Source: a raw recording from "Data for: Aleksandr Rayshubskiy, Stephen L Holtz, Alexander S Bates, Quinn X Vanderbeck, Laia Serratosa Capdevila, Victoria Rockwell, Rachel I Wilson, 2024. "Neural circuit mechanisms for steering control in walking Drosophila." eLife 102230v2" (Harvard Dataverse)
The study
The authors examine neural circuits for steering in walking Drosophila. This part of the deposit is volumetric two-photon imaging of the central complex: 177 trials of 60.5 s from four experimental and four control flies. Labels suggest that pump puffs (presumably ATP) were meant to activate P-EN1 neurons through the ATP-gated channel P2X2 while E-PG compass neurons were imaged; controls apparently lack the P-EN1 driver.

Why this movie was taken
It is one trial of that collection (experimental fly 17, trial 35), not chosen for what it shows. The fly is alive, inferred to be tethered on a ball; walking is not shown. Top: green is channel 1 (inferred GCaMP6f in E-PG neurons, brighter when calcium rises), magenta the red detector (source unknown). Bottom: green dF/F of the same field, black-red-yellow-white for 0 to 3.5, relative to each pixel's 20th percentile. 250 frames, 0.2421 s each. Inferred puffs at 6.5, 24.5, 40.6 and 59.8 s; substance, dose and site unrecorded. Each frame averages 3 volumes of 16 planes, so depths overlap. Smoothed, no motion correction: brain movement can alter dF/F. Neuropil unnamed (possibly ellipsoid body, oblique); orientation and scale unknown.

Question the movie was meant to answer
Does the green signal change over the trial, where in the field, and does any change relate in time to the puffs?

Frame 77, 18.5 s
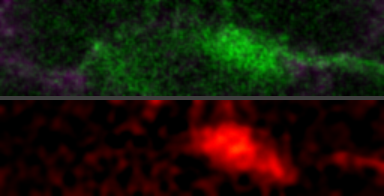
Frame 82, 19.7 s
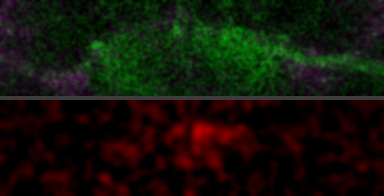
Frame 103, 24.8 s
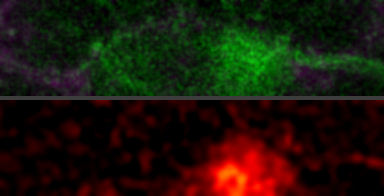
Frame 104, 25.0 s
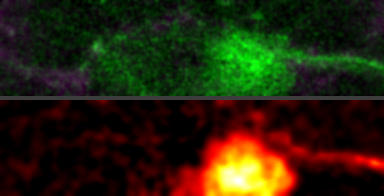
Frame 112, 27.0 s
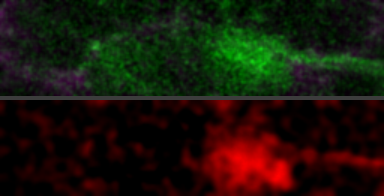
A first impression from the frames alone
Unprompted E-PG bumps drift one way and restart upstream, not where they died. Seen in the frames: the bump at 18.5 s lies in the upper flank and is near the apex by 19.0-19.7 s. The same sequence recurs at 37.9 to 39.6 s, 51.8 to 53.5 s and 57.1 to 59.0 s. Each bump fades near the apex, and the next clear one starts back in the upper flank; no return journey is resolved. Established knowledge: a ring attractor that stores heading should revive the bump near its last position unless the fly turned meanwhile. Inference: the repeated reset argues against simple storage of the last position. It could instead reflect a preferred ignition site with a built-in directional bias, a stereotyped turn at each walking bout, or an unseen return while E-PG calcium is below detection.

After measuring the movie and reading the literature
Fly compass bump drifts one way, then reappears
In one fly brain recording, the compass activity patch slid the same way in four of four clear unprompted episodes and reappeared further back, but without a record of the fly's turning, and with half the ring out of view, a failure of heading memory cannot be concluded.

The deciding test cannot be run. Whether a displaced restart breaks heading memory depends on whether the fly turned meanwhile, and walking is not in these files. Restart position was not scored in other movies, and controls were not tracked.

E-PG neurons form a ring whose patch of activity, the bump, follows heading. The reader saw unprompted bumps slide from right flank to apex, die there and restart upstream, and took this as evidence against storage of the last position.

The drift is real. In this movie 4 of 4 clear unprompted episodes move the same way at 16-25 deg/s, each with a confidence interval above zero, and image shifts are at most half a pixel. Counting automatically detected unprompted episodes in four movies from two flies, 10 of 11 with significant drift go towards increasing angle. That favours a directional bias and speaks against my first reading that drift goes both ways. Reverse passages in trial 10 (3 seen) all follow puffs and may be evoked.

The restart is less secure. All 4 onsets are in the upper flank, but a faint return precedes 1 of 4 (15.4-17.8 s), in a window I chose by eye and with a lower-flank signal of only 0.09. In another 1 of 4, the bump passes the apex to about 131 deg instead of fading there. The other returns are unseen. Right and left halves are anticorrelated in puff-free frames, which fits a dim bump elsewhere but also inhibition; the four-event average shows no significant activity on the left afterwards.

Projection could have produced part of this. Each frame averages 3 volumes of 16 planes, an oblique ring is flattened, the lower arc is cropped, and the dF/F scale set by the puffs hides faint signal. These could make a moving bump seem to fade and restart. They are unlikely to create the drift itself.

Seen: drift, displaced reappearance, one faint return. Untested: cause. The economical account is a heading bump in a turning fly, perhaps with same-direction turns; a preferred ignition site is not excluded.

The source paper says that the bump often moves spontaneously and that trials with a fading bump were discarded. The nearest known statement, in a model paper summarising Seelig and Jayaraman, is that a faded bump typically reappears in place when the fly resumes moving. The displaced restart is not a contradiction, because nothing shows that this fly stood still. Interest is low.

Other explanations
1. Stereotyped same-direction turn at each walking bout (about 18%). For: slopes of 16-25 deg/s in 4 of 4; 10 of 11 significant unprompted episodes one way. Against: none direct. Untested without yaw.
2. Preferred ignition site or built-in directional bias of the network (about 10%). For: the same counts; 4 of 4 onsets in the upper flank. Against: bumps also sit on the left in trials 10 and 23; weak return before 1 of 4 onsets. The camera sees mainly the upper arc, so onset sites are selected.
3. After-effect of ATP or P-EN1 stimulation (about 5%). For: puffs drive this same flank. Against: trial 23 drifts 29 deg/s (CI 23-36) at 5.7-7.5 s, before its first puff at 14 s, and fly 19 trial 32 drifts with no puff logged.
4. Motion or display artefact (about 2%). Shifts are at most 0.5 px, but the red channel correlates 0.30 with the flank.

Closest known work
Nearest: PMC5306390 (opened, passages), a model paper summarising Seelig and Jayaraman 2015: when a fly is stationary for long, the bump sometimes fades and typically reappears in the same place. Same: fading and reappearance of the E-PG bump. Differs: here reappearance is displaced, after seconds, with no walking record. The original was not found in search. Left as new: only the displaced restart and the one-way count, both without behaviour.
PMC5440168 (opened, passages): the E-PG bump tracks turning in darkness with some drift; amplitude varies with angular velocity. Differs: heading is measured.
PMC5529380 (opened, passages): model bump that persists and occasionally drifts. Differs: no fading and upstream restart in the passages read.
PMC12321575 (opened, passages): bump amplitude and accuracy vary with cue. Differs: no restart analysis in the passages read.
PMC10881397 (opened, passages): not informative on E-PG fading.

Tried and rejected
Not possible: end phase against next onset phase compared with yaw (no ball data), separate planes, and the lower arc (out of frame). Not done: restart scoring in other movies; tracking in controls. Rejected: image motion as the main cause. Withdrawn from my first draft: that trial 10 refutes one-way drift; its reverse passages follow puffs, and its two unprompted episodes are negative but not significant. The one significant decreasing episode (trial 23, 56.9-57.9 s) is not robust: over 57-59 s the slope is +13.6 because the bump goes back up. Four-event average: ridge from flank to apex, no significant left continuation. Lagged correlation: flank leads the region beyond the apex by 0.7 s (r 0.34), with no full circuit shown. Searches for published fade-and-restart work gave little.

